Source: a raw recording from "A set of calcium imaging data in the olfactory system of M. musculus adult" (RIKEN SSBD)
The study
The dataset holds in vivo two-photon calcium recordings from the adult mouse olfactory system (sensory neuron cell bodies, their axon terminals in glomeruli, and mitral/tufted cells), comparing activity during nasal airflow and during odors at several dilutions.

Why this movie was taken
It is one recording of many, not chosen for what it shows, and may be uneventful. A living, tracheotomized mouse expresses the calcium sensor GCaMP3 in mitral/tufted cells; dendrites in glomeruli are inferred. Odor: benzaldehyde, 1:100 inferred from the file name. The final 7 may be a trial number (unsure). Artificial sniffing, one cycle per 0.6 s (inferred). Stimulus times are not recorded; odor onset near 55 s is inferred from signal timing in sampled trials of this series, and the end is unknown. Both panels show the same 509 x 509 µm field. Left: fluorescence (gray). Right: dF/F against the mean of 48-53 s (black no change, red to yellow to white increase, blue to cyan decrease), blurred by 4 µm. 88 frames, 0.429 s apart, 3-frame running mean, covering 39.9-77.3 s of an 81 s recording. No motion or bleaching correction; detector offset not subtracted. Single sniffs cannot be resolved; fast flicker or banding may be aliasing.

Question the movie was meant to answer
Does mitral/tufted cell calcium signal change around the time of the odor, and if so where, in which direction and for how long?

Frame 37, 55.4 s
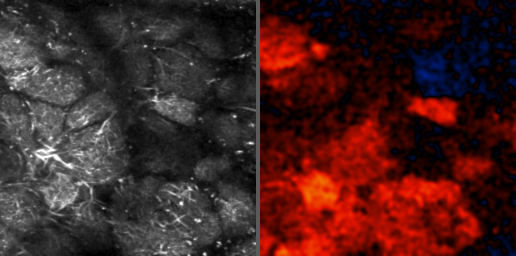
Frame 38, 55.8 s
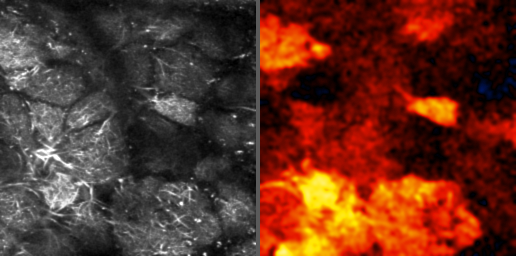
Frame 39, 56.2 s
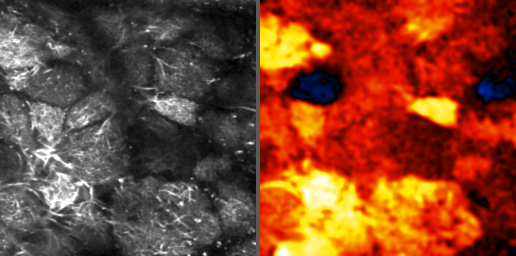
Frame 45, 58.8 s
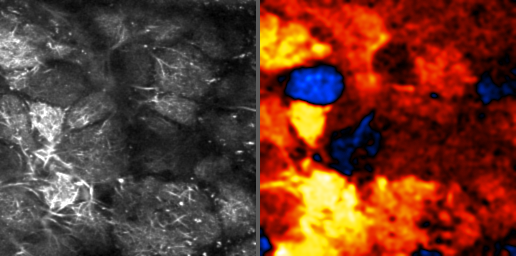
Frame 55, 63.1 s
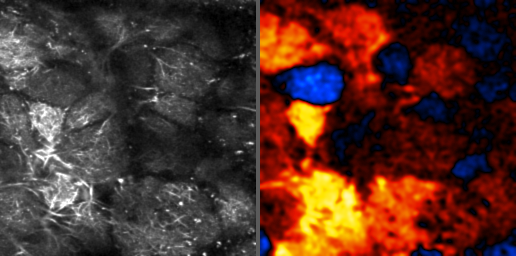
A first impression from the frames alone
A glomerulus that looks neutral during the odor is excited first and suppressed at offset, suggesting hidden balanced excitation and inhibition. In the frames, this tuft rises by about 20% at 55.4 s and falls back near baseline by about 57.5 s. It stays there, with only patchy lows, for roughly 10 s. At 68.3 s, while excited tufts elsewhere are decaying, suppression fills almost its whole outline within one frame interval and deepens to about -18%. A glomerulus scored by mean response during the odor would be called unresponsive. One inference is that odor excitation arrives first, slower inhibition then cancels it, and removing the excitation exposes the inhibition. Alternatives are adapted sensory terminals that give less airflow drive after the odor, or out-of-focus fluorescence from active neighbours that hid suppression during the odor.

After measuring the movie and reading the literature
Neighbours' glow partly hides a glomerulus's early suppression
In three of three trials in one field, a spot in the mouse smell centre that looks unresponsive during benzaldehyde was briefly excited, then partly suppressed (a drop largely hidden, probably by the glow of active neighbours), recovered towards baseline, and fell further when the response to the odor ended.

Mitral and tufted cells send dendritic tufts into glomeruli, and under artificial sniffing they are thought to carry ongoing airflow-driven activity, so a fall below baseline can be read as suppression. What is untested comes first: there is no record of sensory input, no blank trial, no odor valve log and no drug, so mechanism cannot be decided.

The reported raw sequence is there in one glomerulus in 3 of 3 trials: about +25% at 56 s, near zero from 57 to 67 s, then -17 to -19% at 70-73 s. Movement is at most 0.2 pixel, no frame is duplicated, and the dip follows the glomerular outline. The 3-frame average blurs timing but cannot create the dip.

The neutral plateau is less simple. Nearby gaps brighten during the odor and the target's raw plateau is higher near active neighbours. Contrast of the target's own dendrites, which smooth haze should not change, falls 23-29% at 57-58 s, recovers to -9 to -14% by 63-66 s, and drops to -35 to -40% after the odor, in 3 of 3 trials. A frozen target with real haze added gave at most 4% error through the plateau and 7% at offset.

Several measurements limit this. Leaving out bright dendrites weakens the 59-62 s suppression to -11 to -18% and 63-66 s to -2 to -10%. Subtracting only the dark area on the right leaves the odor period nearly neutral. The ratio of raw signal to texture is about 1.4 at onset but 0.5 after odor, and a haze model fitted without the plateau misses it by 2-5 points. Diffuse neuropil could therefore differ from the resolved dendrites. Early suppression is secure for resolved texture; late-odor suppression is not, and haze as the main mask is likely rather than shown.

Equal suppression throughout, the first reader's refutation, did not occur. Nor is balance shown. Of 15 regions seeded by eye, 7 had a post-odor texture drop in all trials, so the drop is common in this field. Another region with hidden odor suppression rose after the odor, so masked inhibition does not generally become an offset drop. Sensory after-suppression is at least as likely as uncovered inhibition; glutamate imaging elsewhere links mitral/tufted suppression to reduced input.

Persistent post-odor suppression in mitral/tufted glomeruli is already described in PMC13066794, and inhibition-shaped benzaldehyde responses and out-of-focus mixing in PMC11908152. The source paper could not be read and its Figure S4 may show this field. What remains is a reproducible single example and a caution: a flat trace from a glomerulus among bright neighbours need not mean no response.

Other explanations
1. Haze only, with equal suppression throughout. For: real early drop plus strong haze. Against: gain is weaker at 63-66 s (-9 to -14%) than at 70-73 s (-35 to -40%) in 3 of 3 trials. 0.05.
2. Offset unmasks inhibition that odor excitation had balanced (first reader). For: late-odor signal is near baseline, more so with bright texture excluded (-2 to -10%). Against: early odor is suppressed, not neutral; in another haze-masked region (near x 134, y 63) gain is about -30% during the odor but +31 to +44% afterwards, so hidden odor suppression does not generally predict an offset drop. No conductance measured. 0.35.
3. Adapted or after-suppressed sensory neurons. For: in 7 of 15 regions seeded by eye, post-odor gain is below -10% or so and beyond 2 pre-odor SD in 3 of 3 trials; dips cover 20-22% of pixels, about half excited during odor. Against: does not itself explain the drop at 57 s. 0.45 for the post-odor part.
4. Different compartments or sister cells: thick dendrites suppressed while diffuse neuropil is not. For: onset raw/gain mismatch; weaker suppression in dim texture at 59-62 s; puncta patterns reproduce between trials, r 0.57-0.78 at 57-66 s. Against: clear opposite-sign puncta are few at 57-62 s (0 of 18 in main, at most about 1-2 of 18 in the others). 0.2 as a contributor; not excluded.
5. Airflow stopped: 0.05; the beat persists, but its identity as sniff alias is inferred.
6. Motion, focus, bleaching: 0.02.

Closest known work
PMC13066794 (opened): NEAREST. Two-photon imaging of mouse mitral/tufted glomerular dendrites; OFF responses anticorrelated with ON and persistent, including suppression after offset. Same: long post-odor suppression. Left as new: only this example's sequence, with early suppression partly hidden in the ROI mean and weakening before the offset drop; I did not find that in the passages read.
PMC11908152 (opened): suppressed and non-monotonic M/T glomeruli, benzaldehyde included; attributes differences from widefield work to out-of-focus light. Differs: scores responses during the odor, and concerns widefield mixing.
PMC8059884 (opened): biphasic (3.5%) and suppressive (7.2%) glutamate signals; M/T suppression usually accompanies reduced glutamate.
PMC3578271 (opened): OFF and INHIBITED responses in juxtaglomerular cells and glomeruli; OFF there is a rise.
PMC4219419 (opened): occasional mitral off-responses, none seen in tufted cells.
PMC4585128 (opened): habituation after 30 s odor.
PMC13116878 (opened): basal glomerular activity depends partly on airflow.
PMC5890244 (opened): sister M/T diversity, first sniff only.

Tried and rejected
First colour decode used guessed stops; replaced after measuring the map and checked against the gray panel (r 0.999). My first draft's 96-98% fit was in-sample; replaced by cross-trial and held-out fits, which are weaker. Its line that two-fifths of an ROI's change comes from outside is withdrawn: that number was a leak coefficient, not a share. Its statement that no puncta rose applied to the main movie only. The target's raw beat falls from 1.6-1.8% to 0.6-0.9% after odor, but neighbours' haze can inflate the odor value and the gain beat (about 3 to 1.7%) is near noise, so it is weak evidence. The 15 regions in a check were seeded by eye and are not a full count.

